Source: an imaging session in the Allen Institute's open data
# A cortical neuron that earned water on its own schedule

One neuron in the upper layers of a mouse's motor cortex was given control of a water port for 17 minutes. The mouse collected water on 70 of 90 trials, which looks like command of the cell. Yet the neuron showed no sign of learning. It produced a large burst about every 15 seconds, much the same rate as in a minute of rest before the task, and the best guide to its next burst was the time since its last. When the mouse finally stopped working and much of the surrounding circuit fell quiet, the cell still produced one more full burst.

The neurons around it were closely tied to behaviour. More than half changed their activity with reward, in a sequence that ran whether or not the controlling cell had burst. This session therefore shows two kinds of activity side by side in one patch of cortex: a population that follows what the animal does, and a small cluster of cells that seem paced largely by their own recent past.

## The circuit and the task

Layer 2/3 pyramidal neurons of motor cortex combine input from sensory cortex, thalamus and each other, and drive the deeper neurons that send commands out of the cortex. A brain–computer interface asks whether the animal can recruit one such cell at will. Usually it can. In the published version of this task, the chosen or "conditioned" neuron roughly doubled its activity within 40 trials, while most neighbours changed little (Daie et al., 2026, bioRxiv preprint).

Here a head-fixed male mouse, nearly six months old, carried the calcium indicator GCaMP6s in its excitatory neurons. The recording followed 143 neurons, 150 µm deep, in a field about 0.7 mm wide. It also captured the neuropil, the mesh of axons and dendrites between them. The location in motor cortex is taken from the protocol. The field was logged as new, and the mouse's earlier training is not recorded.

Each trial began with the port withdrawing and a tone. Whenever the conditioned neuron's brightness exceeded a threshold, the port stepped towards the mouth, faster for a brighter signal. About nine steps within ten seconds brought it within reach, and a lick released water. After a reward, the next trial waited for the cell to dim. From trial 54 the water valve stayed open a third longer.

Activity is given as ΔF/F, the fractional rise above resting brightness. A "burst" here is a large calcium event, presumably many spikes, with any further peaks in the next four seconds counted as part of it. No pupil record or video was available, so small shifts of the brain under the microscope stand in for body movement.

## The conditioned neuron recovered slowly after each burst

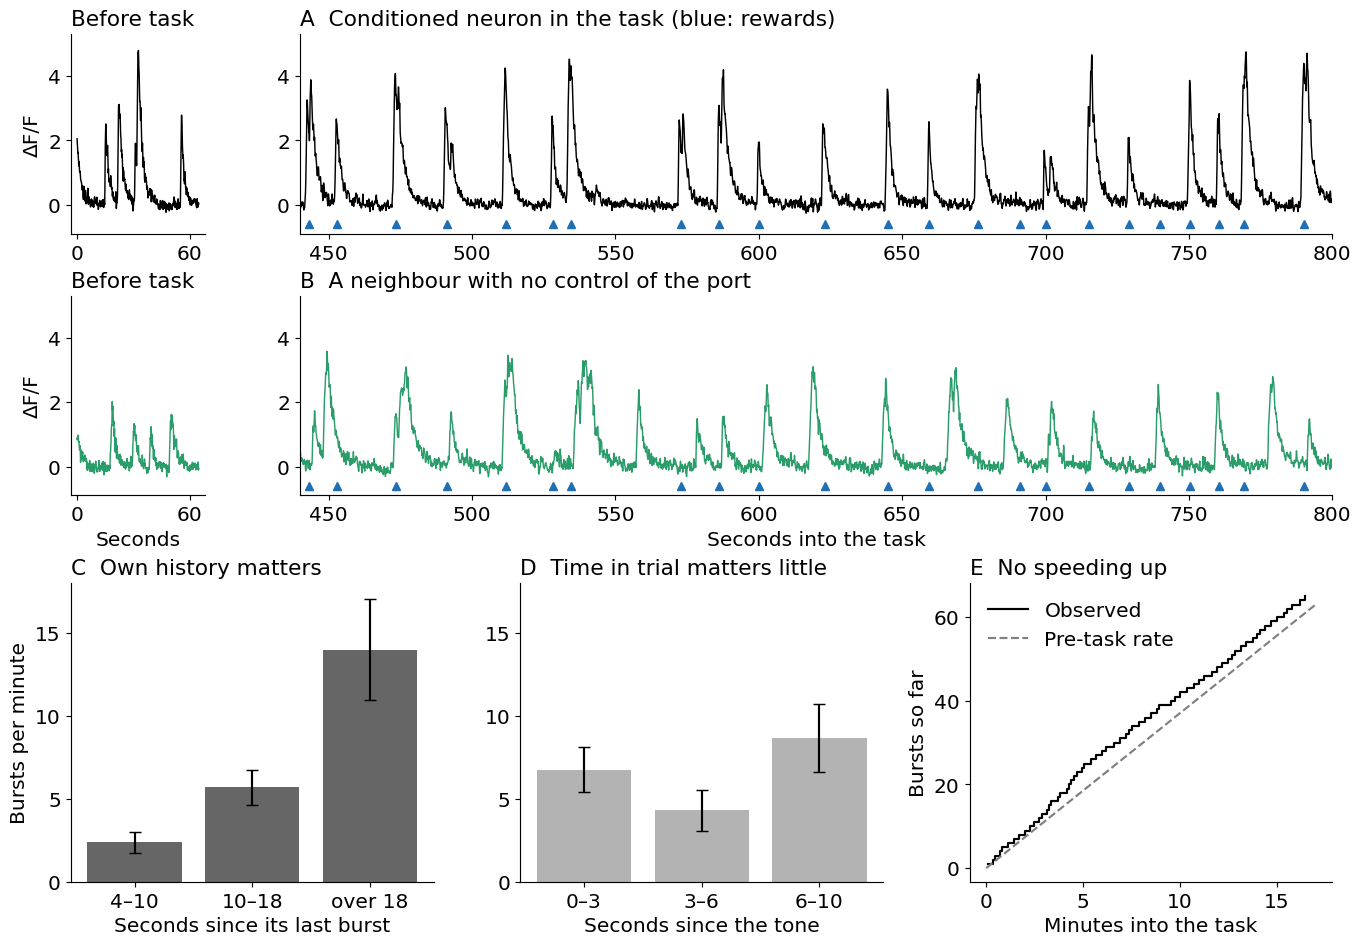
The conditioned neuron alternated between apparent silence and large events (A). It burst 65 times, with a median peak ΔF/F of 3.2, about four times its resting brightness. The median interval was 15.2 seconds, and the range was 5.4 to 39 seconds. The intervals were unusually even. Their standard deviation was 0.39 of their mean, whereas a cell bursting at random after a four-second pause would give about 0.71 (95% range 0.57 to 0.92).

The evenness came from a slowly rising readiness to fire (C; error bars show counting error). Between 4 and 10 seconds after a burst, the cell burst at a rate of 2.4 per minute. Between 10 and 18 seconds the rate was 5.7, and beyond 18 seconds it was 14. Time since the tone produced no comparable climb (D).

Because nearly every burst brought water, drinking could have imposed the pause. Nine rewards that arrived without a burst argue against this. After those, the next burst came in a median of 3.6 seconds, compared with 14.2 seconds after rewards won by a burst. The cell's own history also remained predictive once the timing of rewards and tones was allowed for (p = 0.0005).

Other neurons behaved similarly although they controlled nothing. Of 91 cells with frequent events, 14 were clearly more regular than chance. They burst every 11 to 21 seconds, with variability of 0.33 to 0.51 on the same scale, while the rest were typically close to random (0.70). The most regular (B) was nudged towards firing by reward, but all depended on their own last burst and all also burst before the task. Their activity barely correlated with the conditioned neuron's (−0.12 to 0.13), so they were neither copies of its signal nor followers of its rhythm. They were, however, clustered. Eleven of the 14 lay within 115 µm of the conditioned neuron, compared with 21 of the other 77.

A plausible mechanism is a slow afterhyperpolarization, the long dip in excitability that follows intense firing. In hippocampal pyramidal cells, calcium-activated potassium channels and the sodium pump can sustain it for 20 to 30 seconds after long spike trains (Sahu and Turner, 2021, Frontiers in Physiology). That is the right time scale, but membrane voltage was not measured here. One prediction was only weakly met: bursts with more total calcium tended to precede longer pauses (correlation 0.25, p = 0.05), and peak height alone showed no clear relation.

## Reward did not make it burst more

In the 65 seconds recorded before the task, the cell began four bursts, or 3.7 per minute. Across successive thirds of the task it burst 4.8, 3.4 and 3.4 times per minute (E). Median peak size was 3.1 in the first half of its bursts and 3.3 in the second. Its activity just before reward did not grow over the first 40 trials, the period in which learning is normally seen. The pre-task estimate is rough, but the lack of growth within the task does not depend on it.

The cell was not entirely deaf to events. For a given time since its last burst, it was about 1.7 times as likely to fire in the three seconds after the tone (95% interval 1.0 to 2.8), though only 1.3 times as likely as later in the trial. It was about 1.8 times as likely to fire just after a brief movement (1.1 to 3.0). Both effects are borderline. Such movements preceded 24 of 64 bursts, and the neuropil brightened by about 5% ahead of those bursts, much as it did with any movement, but not ahead of the rest. The other 142 neurons together gave no reliable warning: in held-out data they told the half second before a burst from other waiting periods with a score of 0.56, where 0.5 is chance and shuffled data reached 0.58 one time in twenty.

The likeliest picture is that ordinary input, some of it linked to movement, tips the cell over once it has recovered. Why conditioning failed is a guess. The cell may have had little room to speed up, and a mouse already paid on three trials in four had little need to search for a better strategy.

## Bursts brought water, but noise moved the port too

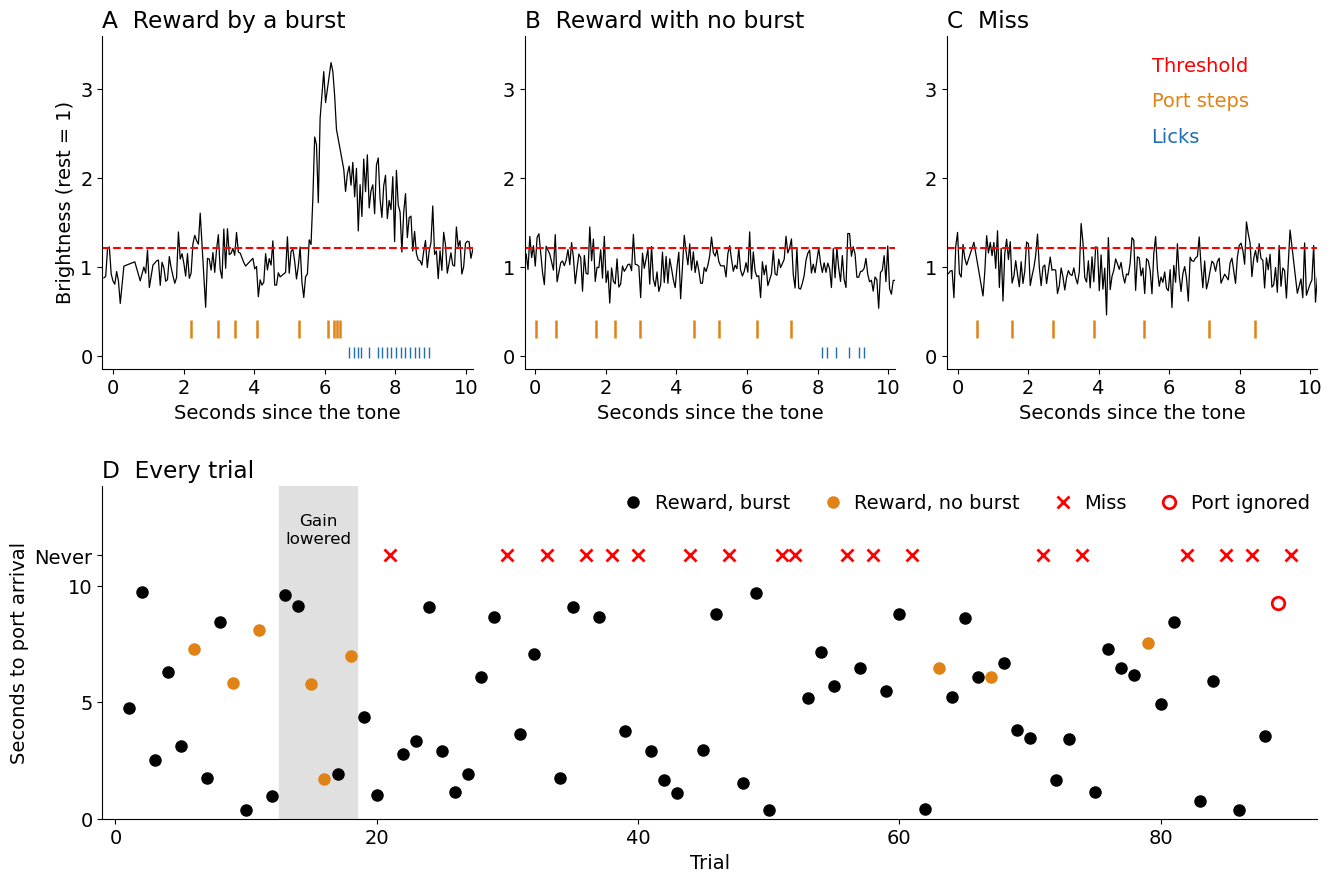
All 61 trials with a burst in time ended in reward, counting a few bursts that began just before the tone. The port started moving about a third of a second after burst onset and arrived a median of 0.67 seconds after onset (A). None of the 20 unrewarded trials had a burst in time. On 19 the port never arrived, and on one the mouse ignored it.

The port also moved while the cell appeared silent (B, C). The threshold lay only about one standard deviation of the noise above resting brightness, and the resting signal crossed it in 15% of images. These crossings were mostly brief flickers without the slow decay of a calcium event, so they were probably measurement noise. About half of all approach steps, 379 of 783, came with no burst in the preceding six seconds. Even on missed trials the port made a median of seven of the nine steps needed. Of the nine rewards without a burst, one rode on the tail of an earlier burst and eight appear to have come mainly from noise.

This explains an apparent decline in performance (D). The mouse succeeded on all of the first 18 trials and on 72% of the rest. The experimenter had lowered the gain twice, at about trials 13 and 19, which slowed the background creep from 1.1 to 0.7 steps per second. Trials without a burst had all paid off until then (6 of 6), and afterwards seldom did (3 of 23). The share of trials containing a burst stayed the same, 67% before and 68% after. The fall in success came from the apparatus.

The mouse seemed to notice the unearned steps. A movement followed within 0.6 seconds of 37% of them, against 19% of comparable waiting moments. The neuropil brightened by about 1%, though few individual neurons responded clearly. The steps did not detectably trigger bursts in the conditioned neuron. Much of the feedback reaching this cortex thus said little about the cell it was meant to train, which may have been a further obstacle to learning.

## Slow recovery made one trial predict the next

After a trial with a burst, the next trial contained one 57% of the time (35 of 61). After a trial without one, the figure was 89% (25 of 28; p = 0.003). This could be read as a mouse that relaxes after success and tries harder after failure.

No change in effort is needed. The next tone typically sounded 6.3 seconds after a successful burst, while the cell was still recovering, whereas an empty trial gave it another ten seconds or so of rest. A simulated neuron that drew its intervals at random from the real ones, and knew nothing of the task, gave 53% and 86%. A recovery time slightly longer than a trial is enough to mimic outcome-dependent behaviour.

The wider population showed a carry-over of its own. Some two dozen neurons became more active at trial start, and their rise was nearly twice as large after a reward as after a miss. But after a reward they started lower (ΔF/F 0.19 against 0.27) and ended no higher (0.31 against 0.35). This looks like recovery from suppression during drinking, and needs no memory of success.

## Reward set off a stable sequence in the surrounding cells

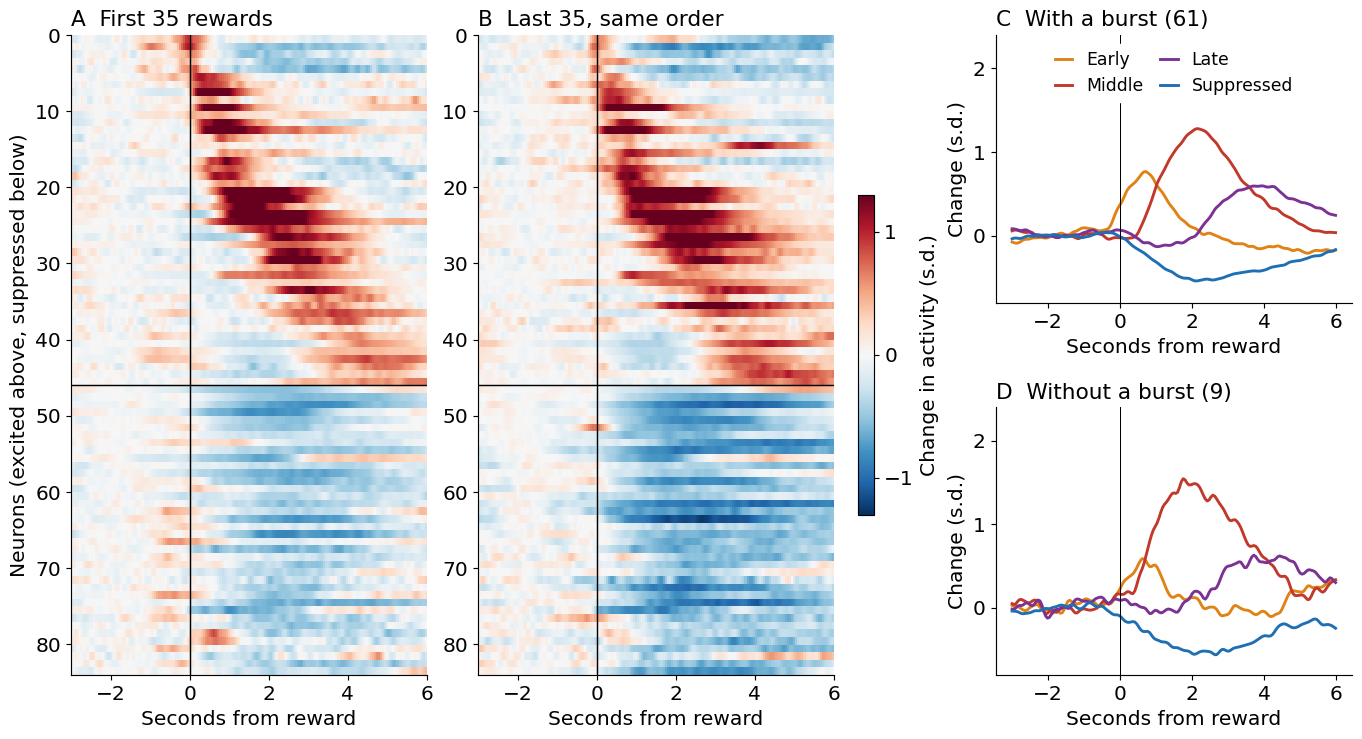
Reward was the strongest organiser of the population among the task's events. Of the other 142 neurons, 84 (59%) changed their activity around it, where about four would by chance. Forty-six were excited and 42 suppressed, with four doing both at different times.

The excited cells took turns (A). Twenty peaked within a second of the first rewarded lick. Twelve peaked between 1.4 and 2.6 seconds, in the latter part of a licking bout that typically lasted 2.2 seconds at about seven licks per second. Fourteen peaked at three seconds or later, after the bout had usually ended. The slow indicator delays all these peaks, but the late group only began to rise about two seconds in (C). The three groups were intermingled across the field.

Most cells kept their place. Peak times in the first and last 35 rewards correlated at 0.84 and differed by a median of 0.2 seconds (B). The sequence also ran when the conditioned neuron had not burst (D). None of the groups differed significantly in response size on those nine trials, although individual cells' time courses matched slightly less well than expected. On one trial the port arrived and the mouse waited six seconds before licking, and the middle group waited too. The sequence therefore belongs to collecting water, and is not an echo of the conditioned neuron's burst.

Neurons in mouse motor cortex are known to respond to reward (Lee et al., 2022, eLife). The stages here probably reflect input tied to reaching the port, licking, and then swallowing or settling back. Since licking and water almost always came together, this session cannot separate a reward signal from those movements.

## Drinking quietened the cells that were active during waiting

From one to three seconds after reward, 36 neurons were suppressed and 20 excited. The suppressed cells were those active while the mouse waited, and their mean ΔF/F fell from 0.33 to 0.11. The neuropil brightened by about 5% as the port arrived and then sank below its waiting level. The suppression was as deep after rewards without a burst, and the cells fell to the same floor throughout the session. Only their waiting activity changed, rising by about 40% as rewards became more widely spaced.

Licking shifted the brain sideways by about 3 µm, which could dim cells artificially, and shifts in depth were not measured. However, the suppression developed over two seconds, while the shift was largest at the start of licking. With sideways motion and the shared neuropil signal accounted for, about 30 cells remained suppressed and nearly as many were excited. The suppression is therefore likely to be real, but it is not clearly more widespread than the excitation.

Drinking seems to replace one active set of neurons with another. Either the input that accompanies waiting and fidgeting is withdrawn, or the drinking cells recruit local inhibition. Inhibitory neurons were not labelled, so both remain possible.

## When the mouse stopped, the circuit moved back towards rest

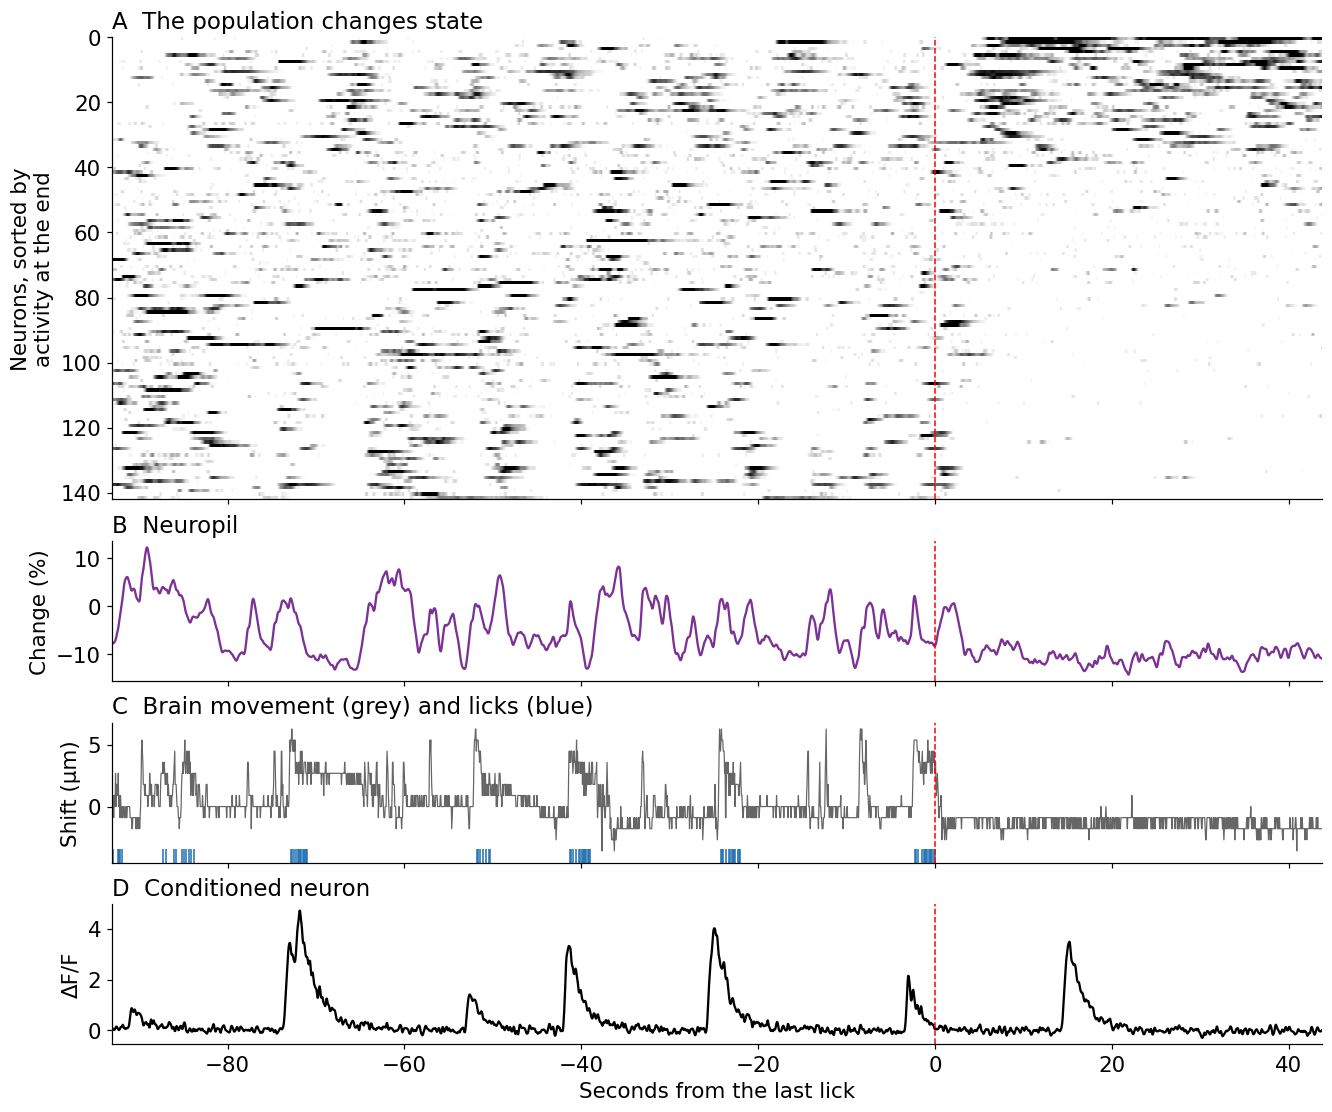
Forty-four seconds before the recording ended, the mouse licked for the last time. Its movements almost ceased (C), and on the next trial it ignored a port that stood within reach for ten seconds. Within about five seconds of that last lick the cortex had changed state. The neuropil settled 5% below its level in the preceding 90 seconds, near the troughs it had reached between movements, and its fluctuations shrank to a third of their usual size (B). It lies 10% below the task average in the figure because the signal had also faded slowly throughout the session.

The change was not a uniform dimming (A). Over the final 39 seconds, with slow drift allowed for, 38 neurons were less active than in any equally long stretch of the working period, while 11 were more active than in any such stretch. Earlier stretches set at most 8 and 7 such records. With a stricter allowance for neuropil light the counts were 25 and 10. The newly active cells produced distinct calcium transients, which argues against a simple slip of focus.

The circuit had been in a similar state before. The pattern of which cells rose and which fell resembled the pattern in the rest period before the task, with a rank correlation of 0.64, or 0.48 with drift removed. No stretch of the working period exceeded 0.37. This patch of cortex may have a resting configuration with its own active members, which was displaced for 16 minutes and then partly came back within seconds.

Mice are known to switch abruptly into disengaged states that are linked to arousal and movement (Hulsey et al., 2024, Cell Reports). A drop in movement-related and neuromodulatory input, perhaps as thirst waned, is a reasonable guess at the cause. It happened only once here.

The conditioned neuron burst 14 seconds into this quiet period, 18 seconds after its previous burst (D). The event was full-sized, with a ΔF/F of 3.5, and came with no licking or visible movement. The cell did not burst again in the remaining 29 seconds, a gap longer than all but one of its 64 intervals, although its rhythmic neighbours kept bursting. A single event cannot show that its rhythm continued, but it shows that a full burst did not require an engaged animal.

## What this one session supports

In this mouse, a high reward rate arose from the slow bursting of one neuron that was already active before the task, helped by noise in the interface. The surrounding layer 2/3 population distinguished waiting, successive stages of drinking, and rest, while giving little warning of the bursts that earned the water.

Whether such slow bursters are a normal part of the circuit is open. The conditioned neuron was brighter at rest than about nine in ten of the recorded cells, and a heavy load of indicator could alter calcium handling, though most of the other rhythmic cells were not unusually bright. Their clustering could reflect shared local input or a local disturbance of the tissue, since the mouse had been injected with a virus whose identity is not recorded. Its transgenic line was free of the epilepsy-like events found in some other indicator lines (Steinmetz et al., 2017, eNeuro), and the bursts here were events of single cells. The published protocol favours neurons that are very active but weakly tied to the tone, so it may sometimes select just this kind of cell: easy to see, good at moving the port, and perhaps hard to teach.

